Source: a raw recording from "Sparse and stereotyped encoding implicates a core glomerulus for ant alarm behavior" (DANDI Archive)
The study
The authors image calcium in the antennal lobe, the brain's first smell centre, of living clonal raider ants (Ooceraea biroi) given alarm pheromones, general odorants or paraffin oil (negative control). They ask how alarm pheromones are represented across glomeruli and how alike this is between individuals.

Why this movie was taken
It is one of many trials across odours, concentrations and ants, not chosen for what it shows. A worker 97-104 days into adulthood expresses GCaMP6s in olfactory sensory neurons (ObirOrco-QF2, 15xQUAS-GCaMP6s; ie1-DsRed also carried). The right antennal lobe is shown, up lateral, right anterior, though the picture may be rotated or mirrored. 3% 4-methyl-3-hexanol is given from 2.3 to 7.3 s. There are 40 two-photon volumes, about 1.2 s apart, over 47.18 s; 0.385 µm per pixel. Left: fluorescence, maximum projection of 8 planes 15 µm apart (35-140 µm deep), dim planes brightened. Right: largest dF/F among planes against the first two volumes, black 0% or less, white +213%; falls are not shown. Sideways shifts were corrected, but movement or depth drift can cause speckle, patches or bright edges. Depth is lost in projection; bleaching is uncorrected.

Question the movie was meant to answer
Does fluorescence in the antennal lobe change around the odour, and if so where, when and for how long?

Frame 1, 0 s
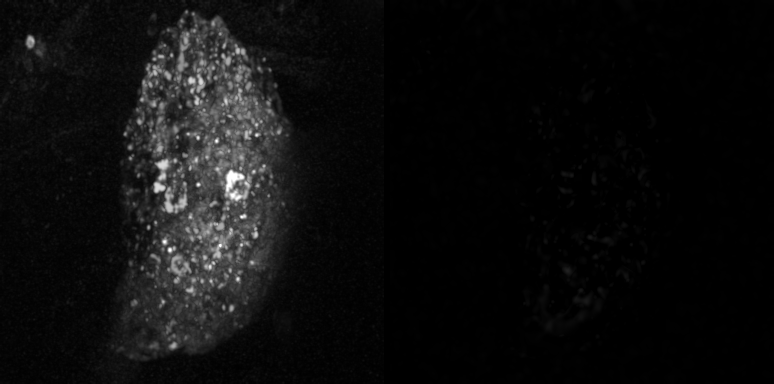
The antennal lobe is at rest here, before any odour arrives. Olfactory sensory neurons in the antenna send their axons into this lobe, where terminals from neurons sharing a receptor are thought to converge on the same glomerulus and pass their signal to projection neurons and local interneurons. Clonal raider ants have roughly 500 glomeruli, fed by a greatly expanded odorant receptor family. Because Orco, the co-receptor of these receptors, drives GCaMP6s, the signal should come from the sensory axons, not from their targets. When an odorant opens the receptor-Orco channels, spikes reach the terminals, calcium enters and GCaMP6s brightens, lagging the spikes and decaying over a second or more.

The axon terminals already fill the lobe with a resting glow, set by both GCaMP amount and resting calcium, so brightness here does not mean activity. The very bright grains and clumps could be dense axon swellings, accumulated indicator or autofluorescent material; the frame cannot tell. The dF/F map is almost empty, with faint scattered flecks and no glomerulus-sized patch, but this volume is half of its own baseline, so ongoing steady firing would be invisible. In about 2 s, 4-methyl-3-hexanol will test which glomeruli, if any, receive the alarm signal.

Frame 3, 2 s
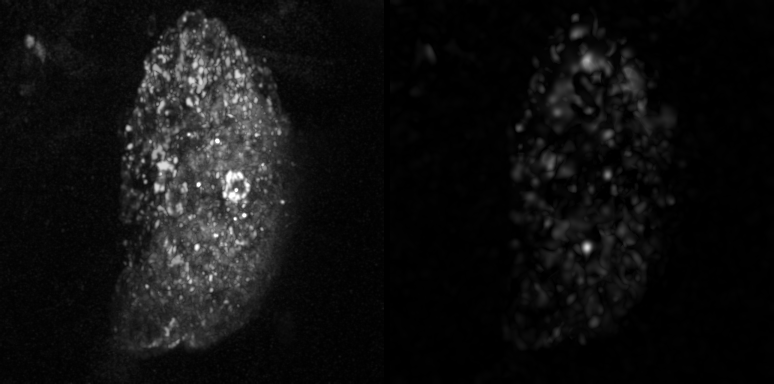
The antennal lobe has probably shifted in depth just as the odour valve opens, so this sudden change cannot yet be read as a smell response. In the volume before, the sensory axons were still near baseline. Now dF/F flecks appear across almost the whole lobe, and the resting image changes with them: bright clumps fade or change outline, one opens into a clearer ring, and a bright body outside the lobe also changes shape and appears on the map. Calcium entry would brighten terminals in place; it would not redraw the structures around them. A slightly different slice of tissue would do both.

The cause could be a muscle contraction or haemolymph pulse moving the brain, perhaps a reaction to the air or odour, but that is a guess. A few compact brighter spots, near one tip and in the mid-lobe, could hide early axon activity. Real glomerular responses should hold their place and outlast the shift.

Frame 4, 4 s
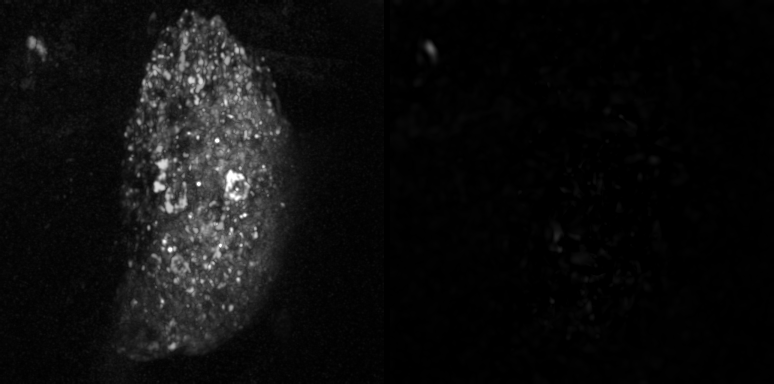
The antennal lobe has settled back close to its starting position, and its sensory axons show no clear odour response about a second after the valve opened. The lobe-wide flecks are gone, the bright mid-lobe clumps have regained their form, and the ring has partly filled in again. That reversal strengthens the case for a brief movement. The compact spots near the tip and in the mid-lobe vanished too, although the odour is still on and GCaMP6s normally fades slowly, so they were probably part of the shift rather than early receptor activity.

Only weak, thin flecks remain, mostly in the half of the lobe away from the tip, with none clearly filling a glomerulus. The small body outside the lobe now stands out on the map. It probably has not returned to its original position along with the lobe, so it is poor evidence of olfactory firing. Odour may still be reaching the antenna, or calcium may be rising too little to see; inhibition would not show here.

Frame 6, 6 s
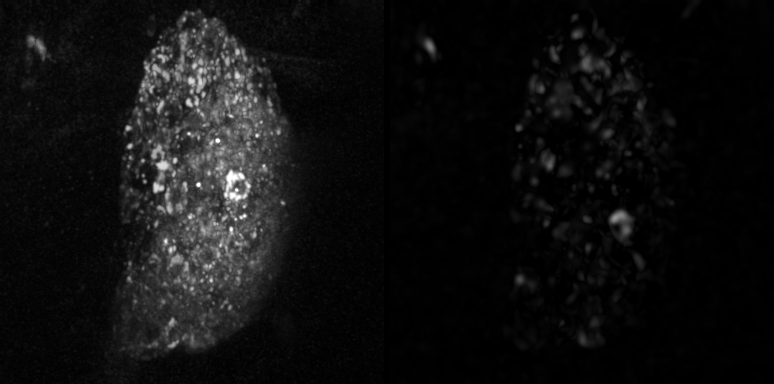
One small part of the lobe now gives the best candidate so far for an alarm-odour response. By about 6 s, with 4-methyl-3-hexanol still on, a compact, rounded patch about the size expected of a glomerulus has brightened strongly beside the bright mid-lobe ring, on the side away from the tip. If it is real, sensory axons sharing a receptor are probably firing and taking in calcium there. The delay after valve opening could reflect odour travel, receptor activation and slow GCaMP6s.

The rest looks like another depth shift. One volume earlier, flecks returned across the lobe while the mid-lobe clumps faded and changed outline, much as at 2 s. Most flecks then kept their places and similar brightness, so the lobe probably stayed displaced; holding position alone no longer proves activity. The patch arose after that shift, which favours calcium, but one volume cannot settle it. A fainter, diffuse patch near the tip remains ambiguous.

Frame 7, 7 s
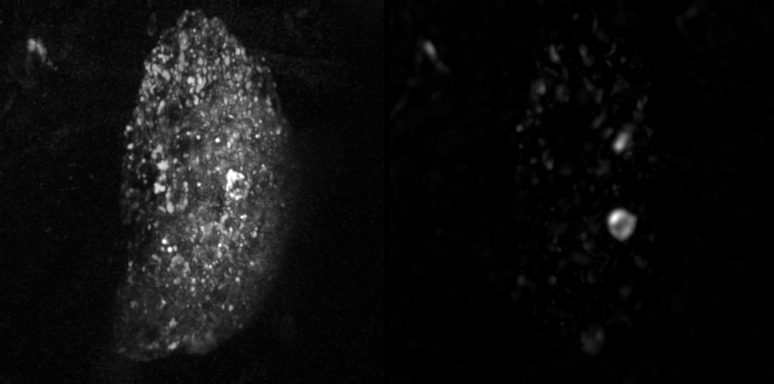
Two small groups of sensory axons now appear to be taking up calcium while the alarm odour is still on. The rounded patch beside the mid-lobe ring stays in place and brightens, and its dark gap at 6 s has largely filled in. A second, smaller, elongated patch has appeared on the tip side of the ring, where there was almost no signal one volume ago. Over the same interval most flecks across the lobe faded, so the lobe is probably moving back toward its baseline depth. Activity that rises as the movement signal falls is hard to explain by displacement, which strengthens the case for the first patch.

Each patch is probably one glomerulus, with the second recruited later or rising more slowly, but its single volume makes it less certain. The first is brightest along its edge; in hornets, single sensory axons have been traced into the outer rim of glomeruli (PMC5469875), though uneven baseline could look similar. The diffuse patch near the tip disappeared, so it was probably movement. A faint round patch now shows at the lobe's far end, where the large shift at 2 s left almost no signal; it could be a third, weaker group starting to respond.

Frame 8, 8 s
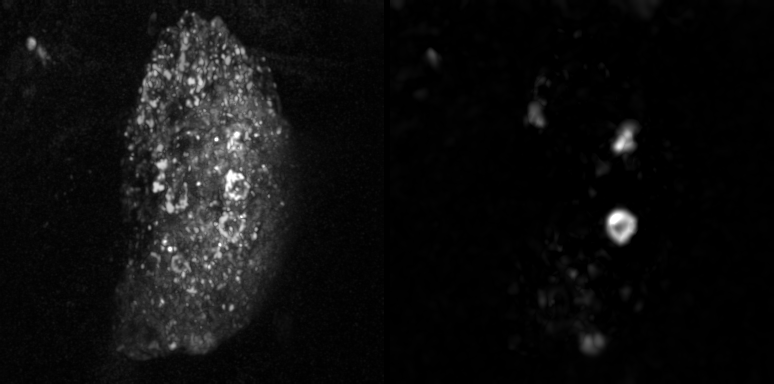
The two candidate glomeruli now look like real odour responses, because their sensory axons keep brightening while the movement signal largely clears. Most flecks in the tip half are gone, yet the rounded patch strengthens in place and is now visible in the fluorescence itself as a new ring beside the older one. That older ring stays almost dark on the map, showing that high resting brightness is not activity. The new ring's bright rim and dimmer centre fit axon terminals packed around a glomerulus's edge.

The second patch has grown into a brighter, lobed shape, either one glomerulus filling in or two adjoining ones. Calcium is still rising about a second after the valve closed, probably through lingering odour, continued firing and GCaMP6s lag.

Two weaker patches, one on the opposite margin toward the tip and one at the far end, each rise by nearly 40% on average and are probably weaker responders. Neither place brightened much during the large displacement at 2 s, and the far-end patch has grown over two volumes while the flecks cleared, so movement is a poor explanation for it. The marginal patch is new in this volume and less certain.

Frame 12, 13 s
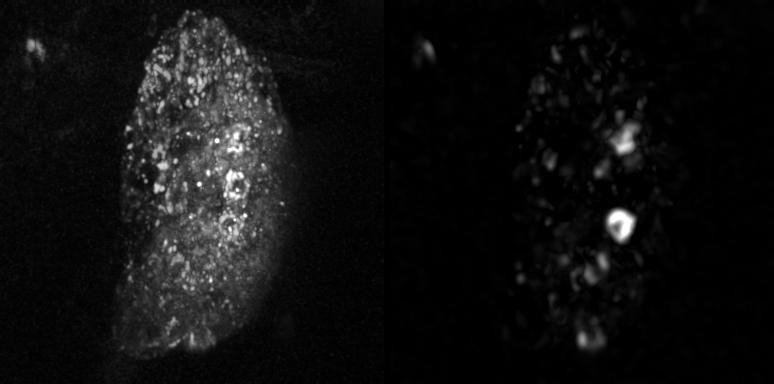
The sensory axons of the two strongest glomeruli keep their calcium high almost 6 s after the valve closed, but both have probably just passed their peak. They rose until about 10 s and have since dimmed by roughly a tenth. GCaMP6s decay alone should have dimmed them further by now, so continued input is likely, perhaps from odour lingering at the antenna, receptors that stay active or slow calcium clearance; the movie cannot separate these. The rounded glomerulus reached the top of the map's scale, so its true peak and early fall are underestimated.

Weaker axon groups have joined. The far-end patch climbs to about 50% near 10 s and persists, and a cluster of small patches between it and the rounded glomerulus brightens by 10 to 11 s, while most of the lobe stays dark; both are probably modest responders. A patch between the two main glomeruli strengthens gradually from 8 s. The candidate on the opposite margin fades by 11 to 12 s and is almost gone at 13 s, as a brief, weak response would be.

At 13 s the lobe probably shifts in depth again: flecks return throughout and resting clumps change outline together. The two main patches survive with slightly altered shapes, as stationary glomeruli sampled at another depth would. Small patches new to this volume are not trustworthy.

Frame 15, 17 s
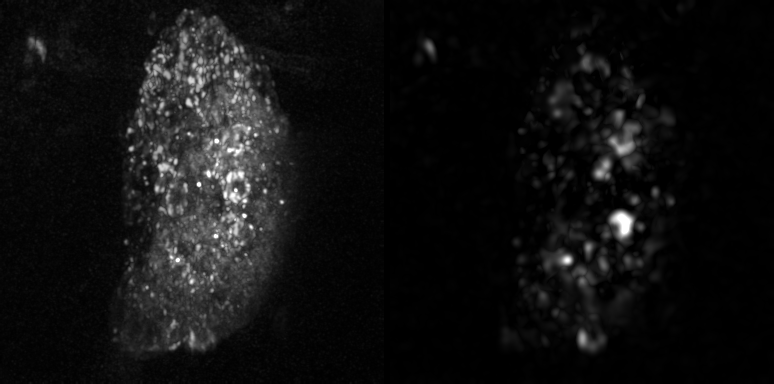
The sensory axons of both main glomeruli are probably losing calcium by now, about 8 to 10 s after the valve closed. The second patch has dimmed to about 60% of its 10 s level and the rounded one to about 70%, and both held near those values from 16 to 17 s although the lobe moved between the two volumes. This fits waning firing and calcium clearance. The rounded glomerulus is still the strongest, and its smaller, altered shape at 17 s is better explained by a different slice than by sudden loss.

The lobe is probably moving in depth again: at 17 s diffuse patches and flecks spread widely, the new ring loses its clear outline and small grains sharpen. A bright spot on the opposite side, toward the far end, coincides with one such grain, so it is more likely displaced tissue than a late responder. The far-end patch dims strongly at 16 s and returns with the flecks, so slice depth affects its apparent size. The shift at 2 s left that place almost dark, however, so raised calcium is still needed to explain it. The patch between the two main glomeruli brightens further. Its brightest spot was also dark in the 2 s shift, which favours a slow calcium rise, although a grain sharpening beside it adds to the signal.

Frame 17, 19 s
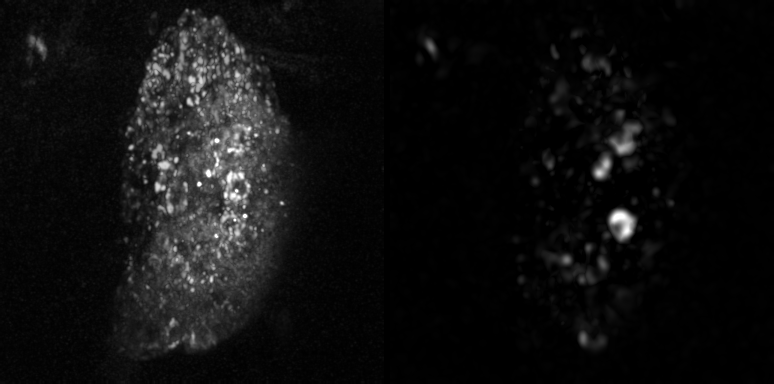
The alarm-odour response now outlasts another movement: at least three groups of sensory axons still hold clearly raised calcium about 12 s after the valve closed. The lobe stays displaced at 18 s, then by 19 s has probably moved back toward its baseline depth, because flecks fade across it while these patches persist. The rounded glomerulus regains its full outline, with a bright rim and dimmer centre, so its compact shape at 17 s was probably a different slice through the same active glomerulus. It remains the strongest.

The two-lobed patch between the main glomeruli keeps its brightness and becomes more compact as the flecks clear, so I now consider it a probable responder, slower than the others. The second glomerulus dims slightly, consistent with slow calcium clearance, though part of that loss could be the depth change.

The bright spot on the opposite side fades with the flecks, supporting displaced tissue. The far-end patch is down to about half its 10 s level but stays in place as the flecks clear, which fits a weak responder that is recovering.

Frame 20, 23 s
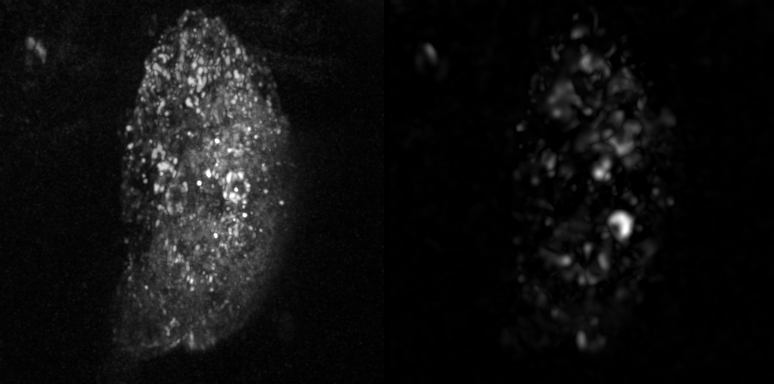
The sensory axons of three groups still hold raised calcium almost 16 s after the valve closed, but two of them are well into recovery. The best evidence is at 21 s, when the lobe is quieter: all three patches keep their places, while the second glomerulus has fallen below half of its 10 s level and the rounded one to about two thirds. The patch between them has barely dimmed. This decline is still slow, suggesting that firing or calcium clearance is prolonged well beyond the odour pulse, since GCaMP6s decay alone should be faster.

From 22 s the lobe probably shifts in depth again, as flecks return throughout and resting clumps blur or change outline. The second glomerulus and the two-lobed patch then look more broken, so those changes cannot be credited to calcium alone. The rounded glomerulus stays strongest but narrows to a crescent as its dark gap widens, through waning calcium, a new slice or both.

The broad patches toward the tip brighten with the flecks, so they are not convincing late responders.

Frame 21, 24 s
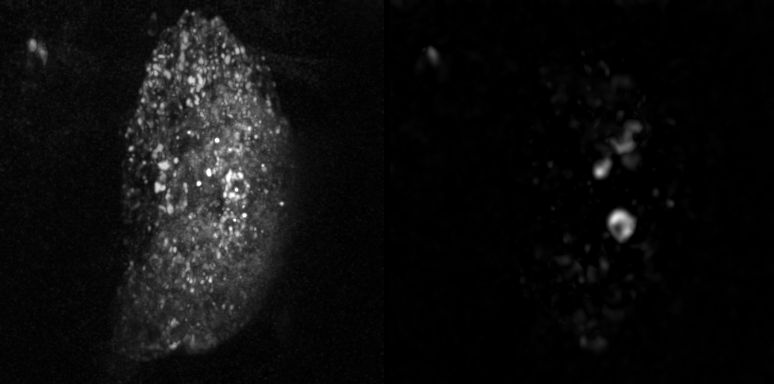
The sensory axons of the rounded glomerulus have lost about half of their rise almost 17 s after the valve closed, while still holding raised calcium together with the second glomerulus and the patch between them. As the lobe moves back toward its baseline depth, the flecks and broad tip patches fade within one volume while all three groups stay in place, again separating calcium from displacement. The rounded glomerulus closes back into a full rim around a dim centre, so its crescent at 23 s was mostly a different slice, not uneven calcium loss. The second glomerulus is down to about a third of its peak.

The patch between the main glomeruli merges into a compact, smooth oval that outshines the second glomerulus, supporting it as a responder. It rose later and keeps about four fifths of its highest level, so these axons probably differ in receptor kinetics, firing or calcium clearance. A faint patch beside the second glomerulus survives the clearing and could be a weak neighbour. The far-end group is almost back to rest, at about a quarter of its 10 s level.

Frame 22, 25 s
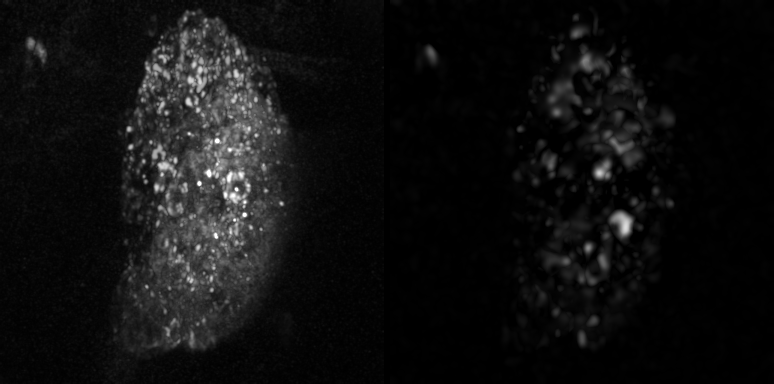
The lobe has probably shifted in depth again, and the sensory axons of the three responding glomeruli still hold raised calcium almost 18 s after the valve closed. Within one volume flecks and diffuse patches return from tip to far end, while resting clumps change outline. So many scattered sites brightening at once, long after the pulse, fit displaced tissue better than a late wave of firing.

The rounded glomerulus opens into a thick crescent, much as in the earlier shift at 23 s. That repeat supports a different slice through an active rim; its calcium need not have fallen on one side. The patch between the main glomeruli stays bright but splits into small lobes. The second glomerulus keeps its V-shaped part while its tipward lobe breaks up, so neither change is a reliable measure of recovery. The faint neighbour beside the second persists, but nearby patches of similar brightness mean this volume cannot confirm it as a responder.

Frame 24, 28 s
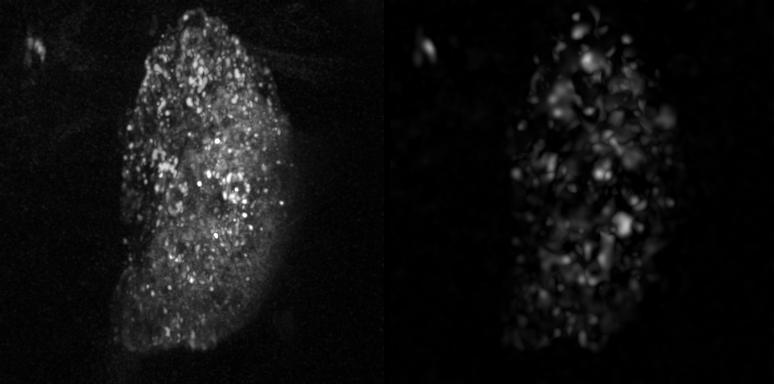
The lobe is probably still sliding away from its baseline depth, while the sensory axons of the rounded glomerulus and the patch between the main pair keep some raised calcium about 20 s after the valve closed. Flecks strengthen over two successive volumes from tip to far end, small grains sharpen, and the body outside the lobe brightens with them. This is a progressive displacement, not the quick return seen at 24 s.

The rounded glomerulus shrinks from a thick crescent to a smaller, dimmer patch, and the third responder fades into a few small lobes. Both fall while displaced tissue brightens around them, so waning calcium probably contributes, but a slice off-centre would also dim them. The second glomerulus loses its V shape to a short bar no brighter than its surroundings, so its activity can no longer be judged here. The elongated far-end patches grow with the flecks and are not convincing late responders.

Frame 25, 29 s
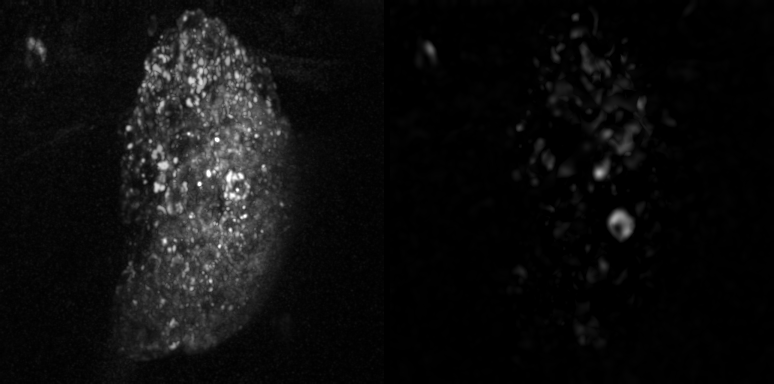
The sensory axons of the rounded glomerulus still hold clearly raised calcium almost 22 s after the valve closed, but less than at 24 s. The lobe has probably moved back toward its baseline depth: flecks fade sharply, small grains soften and the older resting ring regains its outline. As they fade, the rounded glomerulus expands from a small patch into a complete rim around an off-centre dark core, so its shrunken shape at 28 s was a different slice. Its average brightness does not recover with the shape, however, and stays about a third below the quiet volume at 24 s. Waning calcium therefore accounts for real dimming.

The patch between the main glomeruli becomes one compact spot with a short arm, smaller and about a fifth dimmer than its oval at 24 s, so its axons are also recovering, more slowly. The second glomerulus regains a V-shaped patch, but it is now barely brighter than the flecks around it. Its calcium has probably fallen furthest of the three, to about a quarter of its peak, although flecks remaining in the tip half mean the return is incomplete. The elongated far-end patches almost vanish, supporting displaced tissue there.

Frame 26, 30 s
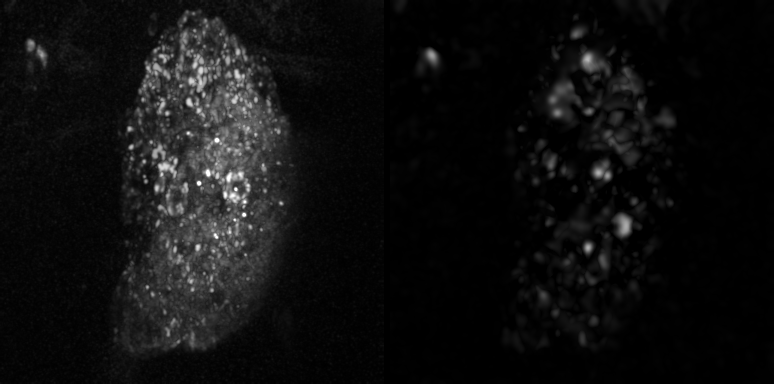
The lobe has probably slipped in depth again, while the sensory axons of the rounded glomerulus and the third responder still hold raised calcium about 23 s after the valve closed. Within one volume flecks return from tip to far end, small resting grains sharpen, the older ring loses its outline and the body outside the lobe brightens with them. The rounded glomerulus goes from a full rim to a smaller, compact crescent whose brightest part is unchanged, repeating its shape change in earlier shifts, so this is more likely a different slice than recovery. The third responder keeps its main spot at the same brightness, and a second spot lights up beside it. That second spot was also bright in the 2 s shift, when the valve had only just opened, so it is probably displaced tissue and not part of the response.

The second glomerulus is lost in a mosaic of dim patches with dark seams, perhaps neighbouring glomeruli sampled off-centre, so its calcium cannot be judged. The bright spots near the tip and toward the far end lie where spots flashed in the 2 s shift. This repeat strongly supports displaced tissue over late responders.

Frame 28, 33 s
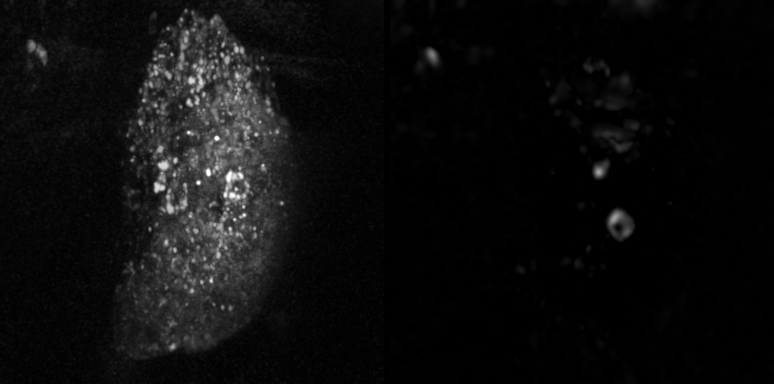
The sensory axons of the rounded glomerulus and the third responder still hold raised calcium nearly 26 s after the valve closed. The lobe stays displaced at 31 s, then within one volume probably returns close to its baseline depth: flecks almost vanish from the far half, small grains soften and the resting clumps regain their outlines. This quieter volume is a better test of calcium than the previous two.

The rounded glomerulus reopens from a compact crescent into a full rim around a dark core. The third responder's lobes rejoin into one spot with a short arm, so its splitting at 30 s was mostly a slice effect. The second glomerulus shows at most a faint V-shaped remnant, no clearer than the dim bands beside it, so its axons have probably nearly recovered. Such unequal recovery suggests that receptor kinetics, firing or calcium clearance differ between these axon groups. The bright spots near the tip and toward the far end are gone or nearly so, supporting displaced tissue.

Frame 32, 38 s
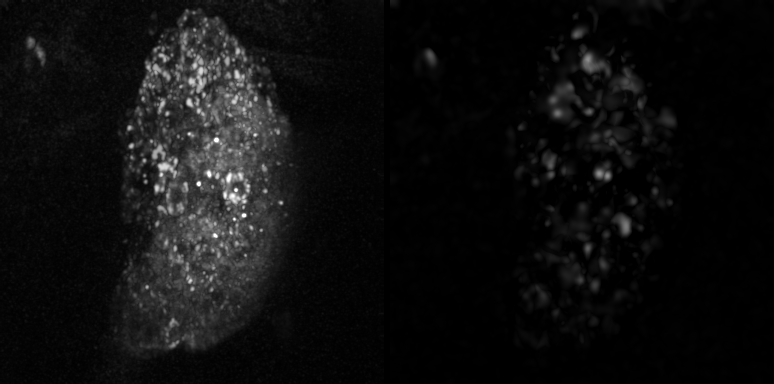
The sensory axons of the rounded glomerulus have lost a further large share of their calcium by about 30 s after the valve closed, while the third responder holds most of its signal. Between 33 and 35 s, when the lobe is still quiet, the rounded glomerulus dims by about half, so this loss is mainly falling calcium. The lobe then probably drifts away from its baseline depth. Flecks build gradually, most strongly in the last volume, as small mid-lobe grains sharpen and resting clumps change outline. The rounded rim opens into a crescent as this happens, which a slice moving off its centre can explain.

The third responder's main spot dims by only about a tenth, so its recovery is very slow. A second spot joins it as the lobe drifts, in the place that also lit up in the 2 s shift, and is probably displaced tissue.

The second glomerulus keeps a faint V-shaped trace until 36 s, perhaps the last of its response, then is lost among displaced tissue. Broad patches near the tip rise with the flecks and are not convincing late responders. The body outside the lobe does not brighten this time, so it is a less dependable movement marker than I suggested.

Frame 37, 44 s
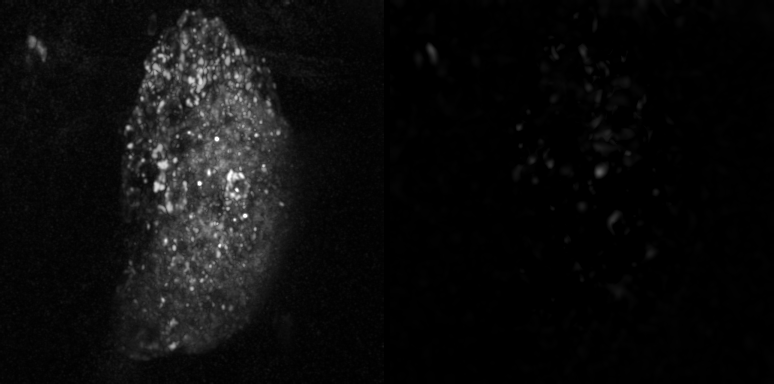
The sensory axons of the rounded glomerulus have probably now lost nearly all of their extra calcium, about 36 s after the valve closed. The lobe stays displaced to 40 s, slips to a different depth at 41 s, returns to its earlier displaced position at 42 s, then settles near baseline at 44 s. This allows like-for-like comparisons. In matching displaced volumes, the rounded glomerulus is smaller and dimmer at 42 s than at 40 s; in quiet volumes, its full rim at 33 s has become a faint, open hook by 44 s. Bleaching and imperfect depth matching could contribute.

The third responder is reduced to one compact spot as its companion disappears with the flecks, again marking the companion as displaced tissue. The remaining spot has lost about half its 33 s brightness, less than the rounded glomerulus has lost, and now outshines it. Having risen last, its axons also seem to recover last. The second glomerulus has no distinct trace among faint bands, so it is probably near rest. The broad tip patches vanish at 41 s, reappear in the same shapes at 42 s and vanish again, strongly supporting displaced tissue.

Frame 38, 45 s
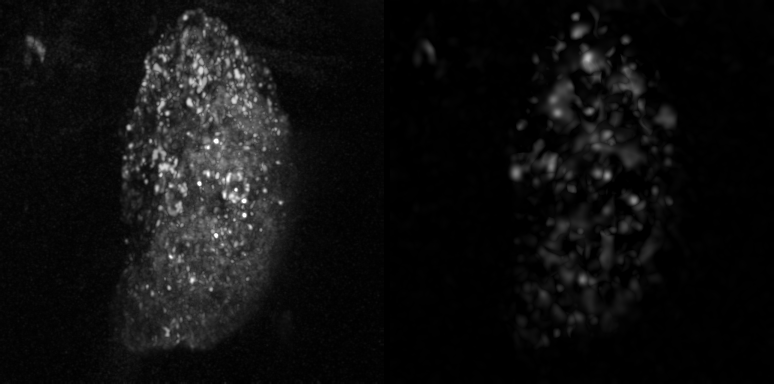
The lobe has probably shifted in depth again, about 38 s after the valve closed, so this volume says little new about calcium. Within one volume, flecks and broad patches return from tip to far end while mid-lobe grains sharpen and resting clumps change outline. Nearly simultaneous brightening at so many sites fits displaced tissue better than renewed firing. A bright spot beside the older resting ring coincides with a newly sharp grain, so it is not a late responder.

The third responder's spot again gains a companion, now the brighter of the two. The companion lies where a spot lit up in the 2 s shift, when the valve had only just opened, so its return shows displacement and not continuing calcium. The original spot, which stayed dark at 2 s, is better evidence that some of these axons' calcium remains, but other flecks are now as bright. The rounded glomerulus loses its faint hook, leaving only dim spots no stronger than their surroundings. This fits axons close to recovery, though an off-centre slice could also hide the remnant. The second glomerulus cannot be distinguished from the displaced tissue.

